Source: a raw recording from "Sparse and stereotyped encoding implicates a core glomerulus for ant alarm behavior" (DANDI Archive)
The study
The authors image the antennal lobe, the brain's first smell centre, in living clonal raider ants (Ooceraea biroi) during odour delivery. They ask how alarm pheromones are represented across glomeruli and how alike this is between individuals.

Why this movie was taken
It is one of many recordings with alarm pheromones, general odorants or paraffin oil control; here the general odorant is undiluted isopropanol, given from 2.3 to 7.3 s. The ant is a worker 98-104 days into adulthood, carrying ie1-DsRed, ObirOrco-QF2 and 15xQUAS-GCaMP6s. GCaMP6s in olfactory sensory neuron axons brightens as calcium rises. Right antennal lobe; up is lateral and right anterior, though the picture may be rotated or mirrored. Left panel: fluorescence, dim planes brightened. Right panel: largest rise among planes over the first two volumes, black 0% or less, white +150%; falls are not shown. Each frame is a maximum projection of 8 of 33 two-photon planes, 15 µm apart, at 35-140 µm depth, so depths are merged. 40 volumes at 0.83 per second (about 1.2 s apart), 0 to 47.18 s; 0.385 µm per pixel. Sideways shifts were cancelled per plane; bleaching and depth drift were not corrected, and movement can cause speckle, patches or bright edges at right.

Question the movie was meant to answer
Does calcium signal in the antennal lobe change around isopropanol delivery and, if so, where, when and for how long?

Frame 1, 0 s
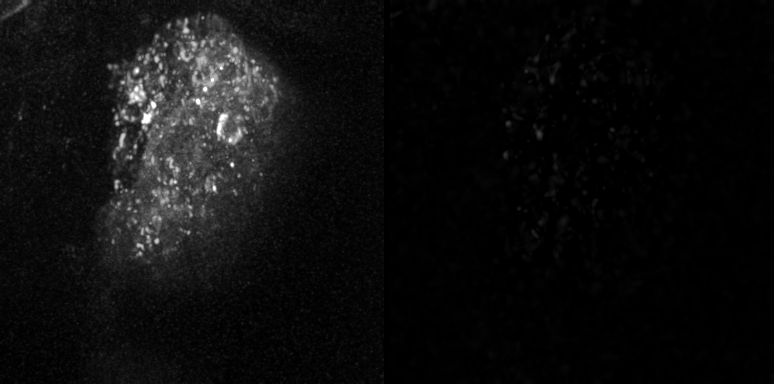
The antennal lobe is at rest here, about two seconds before the odour arrives. It receives the axons of olfactory sensory neurons from the antenna. In insects, each neuron typically expresses one odorant receptor with the co-receptor Orco, and neurons sharing a receptor converge on the same glomerulus, where they synapse onto projection neurons and local interneurons; clonal raider ants have roughly 500 glomeruli. When an odorant opens the receptor-Orco channel, spikes travel to the axon terminals and calcium enters through voltage-gated channels. GCaMP6s, driven here through ObirOrco-QF2, reports that presynaptic calcium, so the interneurons and projection neurons stay unseen. Isopropanol, a small general odorant, will test which glomeruli its receptors feed, and whether their terminals fire only during delivery or beyond it.

The labelled axons fill an elongated neuropil with diffuse resting signal, one bright ring-like profile that may be a glomerular rim, and many bright puncta. The puncta could be dense terminals, but in a worker this old some are probably autofluorescent granules. The change map holds only faint scattered specks, with no glomerulus-sized patch. This volume is part of its own baseline, so that near-darkness sets the noise level and does not prove that the neurons are silent.

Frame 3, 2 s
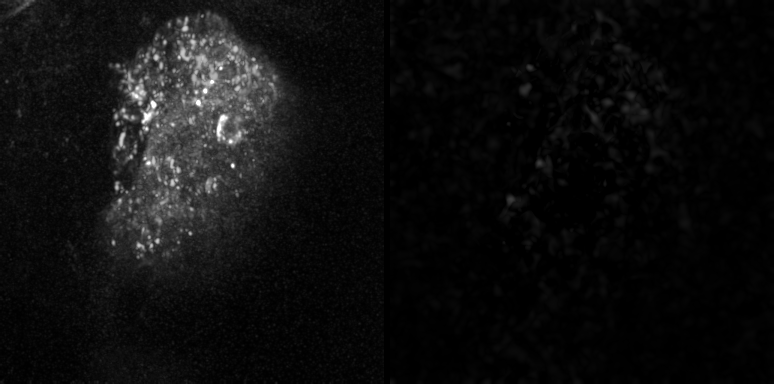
The olfactory sensory neuron terminals show no clear calcium rise yet, although the valve has just opened: this third volume starts at about 2.4 s, roughly 0.1 s after nominal onset. Isopropanol must still reach the antenna, enter the sensilla and open receptor-Orco channels before spikes load the terminals with calcium, and GCaMP6s takes a few hundred milliseconds more to brighten. A lag is therefore expected, and silence now says nothing about whether isopropanol is detected.

The upper lobe keeps its resting brightness, but the axon signal in the lower lobe is already about 8% below the two earlier volumes. That is early for an odour effect, so a small depth movement is likelier than inhibited terminals. The change map, which cannot show falls, gains a few faint, soft patches in the upper lobe and along one edge, but similar weak mottling extends outside the neuropil. As this is the first volume outside the baseline, some increase in noise is expected. The ring-like profile looks less complete and some puncta fade, which also fits movement. An early response in those patches remains possible, and would need to strengthen in the next volumes.

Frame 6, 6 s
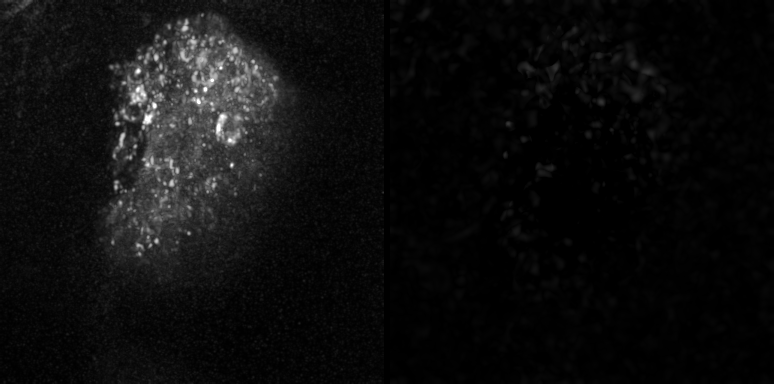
The olfactory sensory neuron terminals show no convincing calcium rise about 3.7 s into isopropanol delivery; instead the labelled axons of the middle and lower lobe have dimmed. The axon signal has fallen step by step since the valve opened, to about 11% below rest in the middle lobe and 15% in the lower lobe, against about 6% in the upper lobe. Fewer spikes in tonically active terminals, or inhibition by local interneurons, could lower resting calcium like this. Movement in depth is at least as likely, because the ring-like profile and bright puncta dim too, and the lower-lobe fall had begun almost as the valve opened, before odour would be expected to act.

The faint patches raised earlier as a possible early response did not build: weak spots come and go between volumes in the upper lobe and along its edge, and none grows into a bright, stable glomerulus. In recordings of two other old workers given isopropanol, rises had begun by about 5 s, so a strong prompt response should have shown here. A slower one remains possible: in a related study of these ants, responses were typically measured several seconds after this stage (PMC11265976). Odour arrival cannot be checked, and neurons without Orco are probably unlabelled.

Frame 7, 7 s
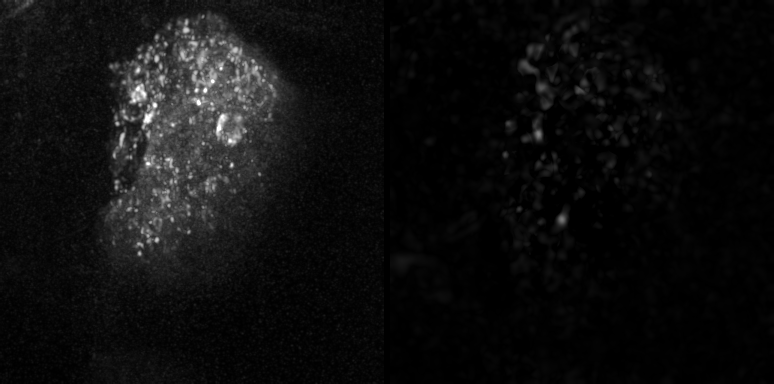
A few patches of olfactory sensory neuron terminals may now be taking up calcium, but movement of the lobe could explain much of this. This volume begins at about 7.3 s, so most of it is scanned just after the valve closes. Two compact rises are equally strong, at roughly +60%: a spot in the lower lobe that was absent one volume ago, and a patch on the lobe's posterior edge, if the nominal orientation holds, that belongs to a broken chain running up to the upper lobe. A delayed response from a few glomeruli is possible, because isopropanol may linger in the tubing or sensilla and GCaMP6s decays slowly.

Against a purely neural reading, the ring-like profile has become rounder and more complete, the dimmed middle and lower lobe partly brightens in the same volume, and weak mottling has spread, as a small depth shift would cause. The edge patch also lies among bright puncta, where slight displacement mimics a rise, and that site already differed clearly between the two volumes before odour. A real response should persist in the same places over the next few volumes and then decay smoothly.

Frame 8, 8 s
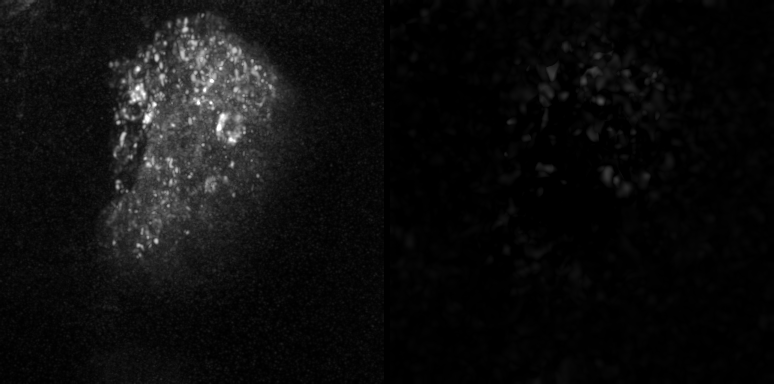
The rise seen as the valve closed did not last, so it was probably movement rather than olfactory sensory neuron terminals responding to isopropanol. About 1.2 s after offset, the compact lower-lobe spot has vanished and the chain along the upper edge has broken into faint remnants. GCaMP6s usually decays over a second or more, so a real calcium rise should have left a fading trace in that spot.

New weak patches appear elsewhere: some across the upper lobe, and a small cluster deeper in the lobe beside a second, smaller rounded profile below the ring-like one. The ring-like profile has also changed again, brighter on one side and less complete, which suggests the lobe is still shifting slightly in depth. A late response of a glomerulus near that cluster remains possible, but the rise is weak and has appeared in only one volume; it would have to persist there to count.

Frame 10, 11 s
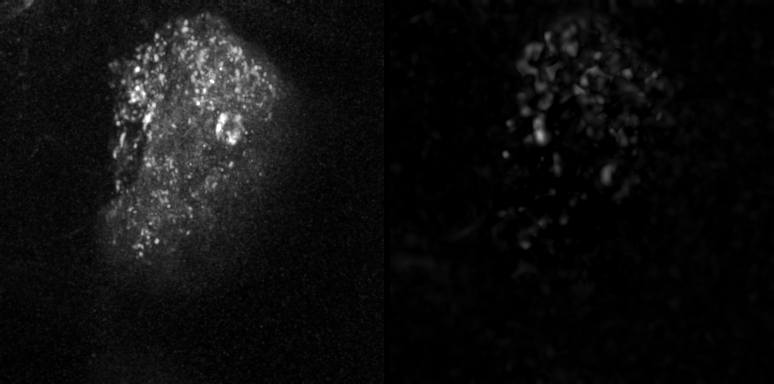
Calcium may be building in a few groups of olfactory sensory neuron terminals after the odour has ended, but tissue movement is at least as likely. The small patch beside the second rounded profile has passed the persistence test set earlier: it holds its place for three volumes, reaching about +40%, and becomes more compact while its neighbours fade. The patch on the lobe edge that flashed at 7 s and vanished at 8 s returns in the same place at about 9.7 s and is stronger at 10.9 s, 3.6 s after valve closure, while upper-lobe patches also become larger and brighter.

The timing does not exclude isopropanol, because in a related study of these ants odour responses were typically averaged over about this time and the next few seconds (PMC11265976). Firing to lingering odour, an after-response or spontaneous activity could all contribute. The doubt is that the edge patch adjoins intensely bright structures and has switched on, off and on again, that the second rounded profile itself grows fainter, and that the labelled axons of the middle and lower lobe remain about 15% below rest. Puncta in the upper lobe also exchange places, as when tissue drifts in depth. A smooth decay would favour calcium, whereas repeated switching would favour displacement.

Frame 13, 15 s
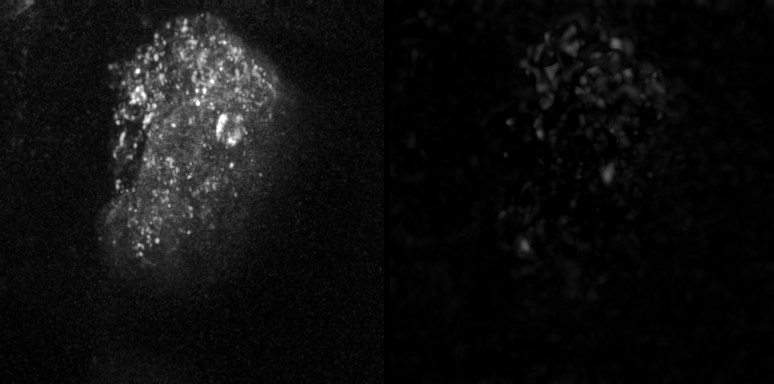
The olfactory sensory neurons still show no clear isopropanol response, and the late changes now look more like the lobe shifting in depth than like calcium. The strong edge patch stays bright through 12.1 s, then loses most of its signal within one volume, as the bright axon structure beside it dims too. GCaMP6s could fall considerably in 1.2 s, but in that same step the dimmed axons of the middle and lower lobe recover by about 6-7% of their resting level, and a patch near the lower end, weak at 10-11 s and lost at 12.1 s, returns more strongly. Such a coordinated switch is easier to explain by tissue moving through the focal planes than by separate glomeruli changing together.

The patch beside the second rounded profile is the best remaining candidate. It loses nearly half its rise at 12.1 s, recovers fully, and is still there 7.2 s after valve closure. Prolonged firing or slow spontaneous activity could sustain it, but without a smooth decay displacement remains at least as likely. In the upper lobe near the posterior edge, several patches peak at 11-12 s and then weaken, which would suit a slow response, but puncta there have also changed and no stable glomerulus forms.

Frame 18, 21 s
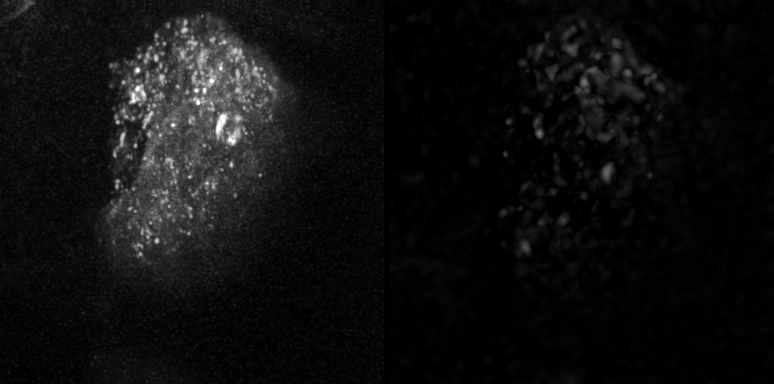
The labelled axons have regained almost all the brightness they lost around odour delivery, while the olfactory sensory neuron terminals show no fresh rise that can be tied to isopropanol. The middle and lower lobe climb back to within about 7% of rest by 21 s, and the ring-like profile recovers fully by 17-19 s. Photobleaching alone would not reverse, so the earlier dimming was either passing movement through focus or a temporary fall in resting calcium; the movie cannot separate them. The lobe seems to be settling into a slightly displaced position.

The patch beside the second rounded profile dims at 17-18 s, then reaches its strongest rise so far, about +55% at 19.4 s, 12 s after valve closure. The patch near the lower end also weakens at about 18 s and returns. That shared dip and late peak suit movement more than GCaMP6s clearing after odour-driven firing, though sustained or spontaneous activity remains possible. Weak rises also broaden, first as outline-like bands through the middle of the lobe at 18 s, then along the upper edge, and by 21 s mainly in the upper lobe. Bands like these could be glomerular borders sliding across the planes; no stable glomerulus emerges.

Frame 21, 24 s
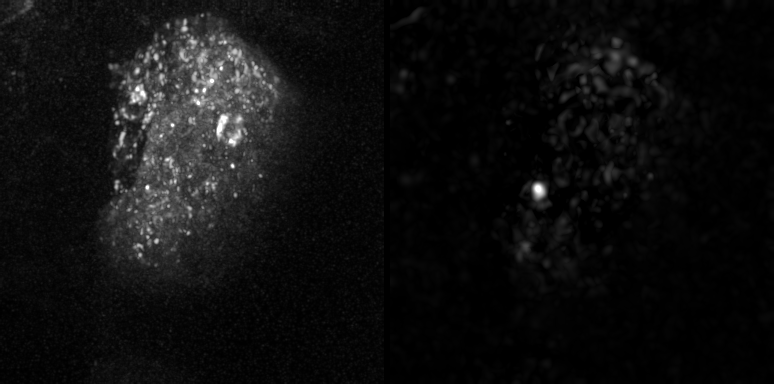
The lobe is probably shifting in depth again, and the sudden strong rise at the posterior margin of its lower half, if the nominal orientation holds, is hard to credit to isopropanol. That spot is almost absent at 21.8 s, moderate at 23.0 s and at the top of the map's scale by 24.2 s, about 17 s after valve closure. A burst of spontaneous firing in one small group of olfactory sensory neuron terminals could load GCaMP6s this fast. However, the spot coincides with a small, intensely bright punctum emerging in the axon signal, as when a granule or dense terminal enters a plane.

Tissue outside the lobe supports movement: faint specks and then a curved strand also appear as rises there. Meanwhile the ring-like profile becomes rounder, rises in the upper and middle lobe form arcs like shifting glomerular outlines, and the lower lobe finishes returning to its resting brightness. The patch beside the second rounded profile, the earlier best candidate, has dropped from its 19 s peak by somewhat under half and narrowed to a streak, so either calcium is slowly clearing or it is leaving focus.

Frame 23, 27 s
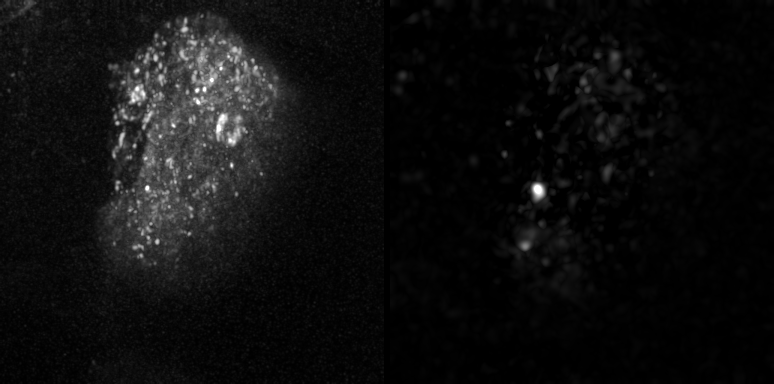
The small spot in the lower lobe is probably a dense axon terminal or autofluorescent granule that has moved into a scanned plane, rather than olfactory sensory neurons responding to isopropanol. After its fast rise it holds the same compact shape at the top of the map's scale through 26.6 s, about 19 s after valve closure, and still matches a single bright punctum. GCaMP6s loaded by one brief burst should have begun to fade over 2.4 s. Sustained spontaneous firing could hold it up, and clipping at the scale's top could hide a modest decline.

Movement is not a complete account, because the strand outside the lobe fades from the map while the spot stays. The arcs in the upper and middle lobe also weaken and rearrange, whereas the patch near the lower end tightens into a small point. The streak left from the earlier best candidate has fallen, unevenly, to about half its 19 s peak. Waning calcium in one glomerulus would do this, but a fall this slow and irregular also fits loss of focus. No glomerulus shows odour-locked calcium.

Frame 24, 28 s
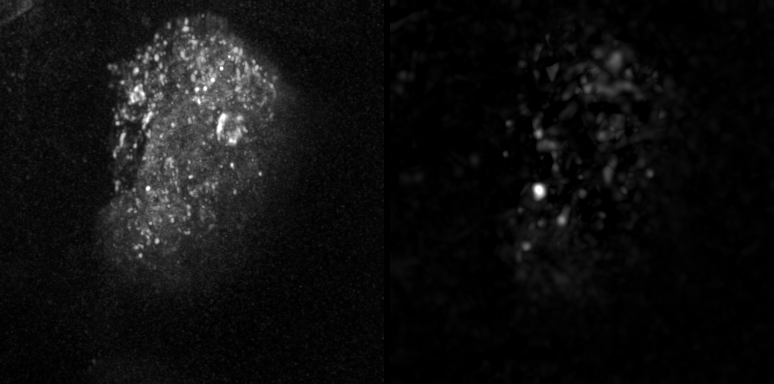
The lobe has probably moved slightly again, because weak rises strengthen at several separate sites within one volume, about 20 s after the odour ended. A wavy band forms across the upper lobe and a broken chain appears along the mid-lobe edge, including the edge site that brightened at 7 and 10-12 s. A small tailed spot emerges in exactly the place where the compact lower-lobe spot flashed at 7 s, while the haze around the patch at the lower end fades. Without any odour now, the return of both 7 s rises together makes it unlikely that isopropanol caused them then.

Olfactory sensory neurons feeding these glomeruli could fire spontaneously together, but the clearer outline of the ring-like profile in the same step, the bands and the tailed shape fit glomerular borders and dense axon terminals sliding repeatedly through the scanned planes better. The persistent spot has now held its place and compact shape near the top of the map's scale for about 3.6 s. That strengthens the case for a displaced terminal or granule over a single calcium burst, though sustained firing is not excluded.

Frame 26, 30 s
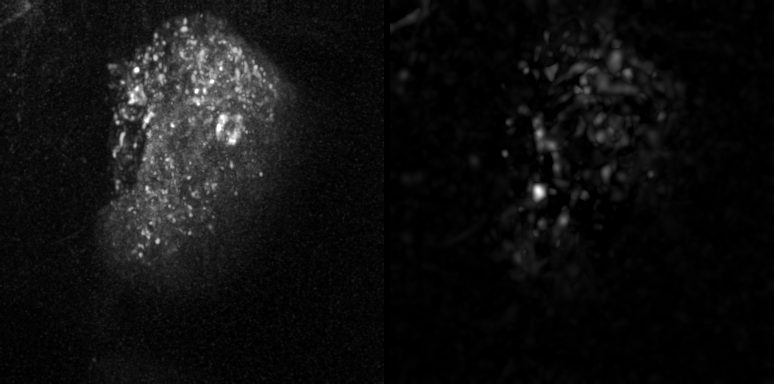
The lobe is probably still shifting back and forth in depth, with no isopropanol-locked activity in the olfactory sensory neuron terminals about 23 s after valve closure. The strand outside the lobe, where glomerular terminals are not expected, again appears as a rise at 29 s and stays. The chain along the mid-lobe edge and the tailed spot both weaken at 29 s; by 30 s the chain returns as a longer, more continuous band, while the tailed spot recovers partly. The rises around the ring-like profile form curved, cell-like outlines, as expected if its rim were sliding through the planes. Spontaneous calcium in a few terminals could add to this, but would not explain the strand.

The persistent lower-lobe spot stays compact about 6 s after reaching its peak, though its saturated core shrinks at 30 s. This could be the start of GCaMP6s decay or a granule leaving focus; a steady decline would favour calcium.

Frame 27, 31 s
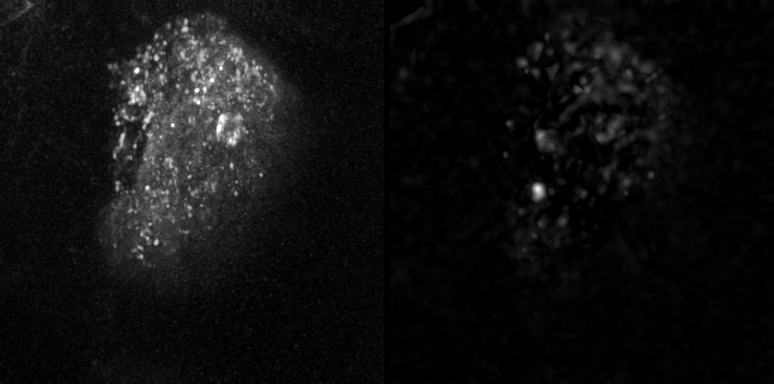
The lobe probably shifted in depth again, with still no sign of isopropanol-driven calcium in the olfactory sensory neuron terminals about 24 s after valve closure. The band along the mid-lobe edge breaks up within one volume: its lower links disappear while its middle broadens into one rounded patch. Spontaneous firing in a single glomerulus could produce such a patch, but the simultaneous loss of its neighbours fits a border sliding through the scanned planes better. Around the ring-like profile, separate rises are replaced by a curved one as the profile looks more filled, and the strand outside the lobe fades, both consistent with movement.

The persistent lower-lobe spot keeps its place and compact shape, with its core slightly dimmer again. About 7 s after it peaked, so small a decline is slow for GCaMP6s clearing after one burst, so a displaced granule or dense terminal remains likelier, with sustained firing still possible.

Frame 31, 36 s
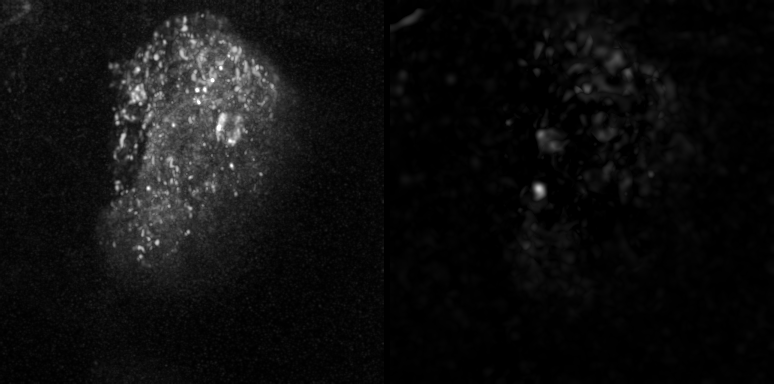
The olfactory sensory neuron terminals still show no isopropanol-locked activity, and the lobe probably shifts and partly returns once more about 28-29 s after valve closure. At 35 s, weak rises strengthen together across the lobe: the tailed spot reappears in the same place, a closed ring forms next to the ring-like profile, and faint strands show up outside the lobe. By 36 s, the tailed spot is gone and the ring is fainter. Terminals would not light strands outside the neuropil, so displacement explains this better than a shared burst of firing.

The rounded mid-lobe patch has lasted about 5 s, brightening and dimming unevenly. Sustained spontaneous calcium in one glomerulus remains possible, but it shows no clear decay. The persistent lower-lobe spot is now about 12 s past its peak; it brightened again around 34 s, then lost roughly a quarter of its rise in the single step to 36 s, as the other sites also faded. Its decline is therefore stepwise and shared with the movement rather than a steady GCaMP6s decay, which favours a dense terminal or granule wavering in focus.

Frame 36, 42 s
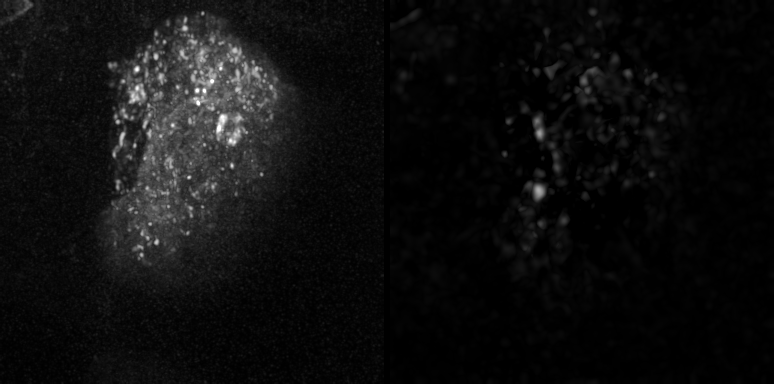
The lobe probably keeps moving between nearby depth positions, and the olfactory sensory neuron terminals still show no isopropanol-locked calcium about 35 s after valve closure. The mid-lobe patch left open as possible sustained firing in one glomerulus is now harder to defend. It persists through 41 s but turns angular and briefly extends a thin strand toward the upper lobe at 39 s. Within one volume at 42 s it gives way to a chain along the mid-lobe edge, much like the one it replaced at 31 s. Such a reversal fits a border sliding back into the scanned planes better than separate glomeruli exchanging activity. The tailed spot similarly appears at 38-39 s, vanishes at 40 s and partly returns at 42 s.

The persistent lower-lobe spot remains about 18 s past its peak, slightly dimmer and broader. One burst reported by GCaMP6s should have largely cleared by now, so a dense terminal or autofluorescent granule remains likelier, though repeated firing is not excluded.

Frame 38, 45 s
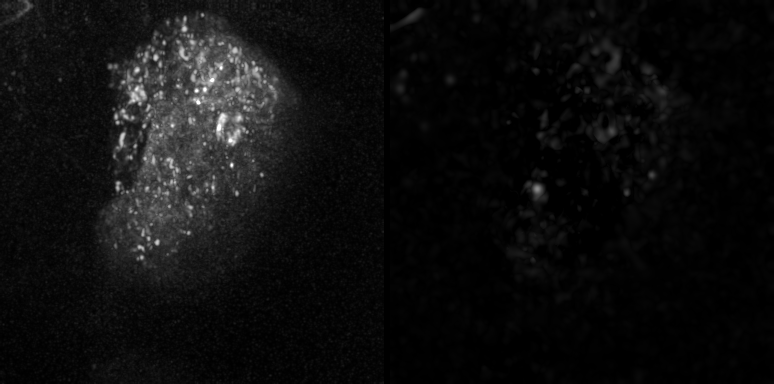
The lobe probably moves through focus again, and the olfactory sensory neuron terminals still show no isopropanol-locked calcium about 37 s after valve closure. The chain along the mid-lobe edge, which had just returned at 42 s, collapses to one small dot within a volume, and most upper-lobe rises dim in the same step. Calcium reported by GCaMP6s would be unlikely to clear so completely from several glomeruli at once. At 45 s the rises return in a different form: an open ring in the upper lobe and a curved band beside the ring-like profile, as sliding glomerular rims would give. The strand outside the neuropil brightens too, which terminal firing cannot explain.

The persistent lower-lobe spot keeps its place about 20 s past its peak, but is now clearly below the map's top, with a smaller core. Such a slow, uneven decline fits a dense terminal or granule leaving focus, perhaps with bleaching, better than one burst; waning sustained firing is not excluded.

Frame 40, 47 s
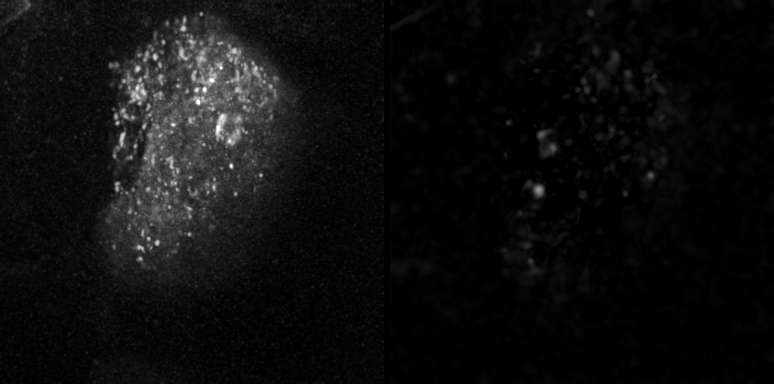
The recording ends about 40 s after valve closure without an isopropanol-locked calcium rise in the olfactory sensory neuron terminals, while the lobe probably still shifts in focus. The open ring in the upper lobe and the band beside the ring-like profile break up at 46 s. The tailed spot of the lower lobe flickers on once more, with short links, and is gone by 47 s, faster than GCaMP6s usually clears. Meanwhile an angular mid-lobe patch becomes a hook-shaped rise with a bright dot. Spontaneous firing in one glomerulus could do this, but its changing outline fits a sliding border better. The strand outside the neuropil fades as well.

The persistent lower-lobe spot stays compact at about half its peak 23 s on, so a displaced terminal or granule remains likeliest. Overall, isopropanol evoked no convincing rise in the labelled Orco axons. The one broad change near delivery was a dimming of the middle and lower lobe from about 2 to 12 s that largely reversed by 17-25 s. It could be a brief fall in resting calcium, but movement through focus is likelier. Weak responses could be missed, and odour arrival was not verified.

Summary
In the ant antennal lobe, olfactory sensory neurons expressing the same receptor are thought to converge on shared glomeruli. An effective odorant should open receptor-Orco channels, send spikes to the axon terminals and raise the presynaptic calcium that GCaMP6s reports. Here no glomerulus lit up during isopropanol (2.3-7.3 s). Instead the labelled axons of the middle and lower lobe dimmed from about 2 s, to roughly 15% below rest by 12 s, and largely recovered by 17-25 s. At 7.3 s a compact lower-lobe spot and a patch on the lobe edge appeared, but both were gone by 8 s; both later flickered on again in the same places, without odour. Weak patches rose at 8-12 s, and one beside the second rounded profile peaked near 19 s and faded unevenly over the next 20 s. A different lower-lobe spot rose at 23-24 s, reached the top of the map's scale, and remained at about half strength at 47 s. From 18 s onward, weak arcs, bands and chains repeatedly formed and broke up, while strands outside the neuropil also changed. Together these suggest the lobe was slowly shifting through the scanned planes, possibly with some spontaneous firing.

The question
The movie answers partly. It shows no convincing calcium rise locked to isopropanol in the labelled Orco axons. At 6 s, 3.7 s into delivery, no stable glomerulus has lit up, whereas in recordings of two other old workers given the same odour, rises began by about 5 s. The candidates at 7 s are lost by 8 s and recur together at 28 s. The patches at 8-12 s come at a plausible time for a response in these ants (PMC11265976), but are weak and scattered while bright puncta change too. The strongest rise starts about 16-17 s after valve closure, too late to assign to the odour. The dimming of the middle and lower lobe overlaps delivery, but it began almost as the valve opened, the ring-like profile and puncta dimmed with it, and brightness jumped between volumes. Movement is therefore likelier than inhibition. In a related study, isopropanol responses fell steeply between about 2 weeks and 2 months of adult age (PMC11265976), so a weak response in this roughly 100-day-old worker would not be surprising. A weak, small, late or inhibitory response could be missed, and odour arrival at the antenna was not verified.

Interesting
1. The lower-lobe spot rises within about two volumes, then persists for 23 s with an uneven, stepwise decline. It is probably a dense terminal or autofluorescent granule entering focus; sustained spontaneous firing is possible (moderate confidence). Unstacked planes, finer depth sampling and simultaneous DsRed or another calcium-independent reference would separate these.

2. The middle and lower lobe dim around odour delivery and then recover, so bleaching alone cannot explain it. Passing movement is likelier than a fall in resting calcium through inhibition (low to moderate confidence). Repeated isopropanol and paraffin oil trials in this ant, with a calcium-independent reference, would tell them apart.

3. The labelled axons form a ring-like profile with a dimmer centre. Terminals may concentrate at that glomerulus's rim, leaving the core to other neurons, but a trachea or cell body could look similar (low confidence). It also appears in other recordings of this ant, so it is a lasting structure. Synaptic and projection-neuron labelling, or electron microscopy, would test it.

4. Bright puncta crowd the lobe of this roughly 100-day-old worker. They could be age-related autofluorescent granules, GCaMP aggregates or dense axon varicosities (low confidence). Comparing young and old workers, with and without GCaMP, using emission spectra, would distinguish them.

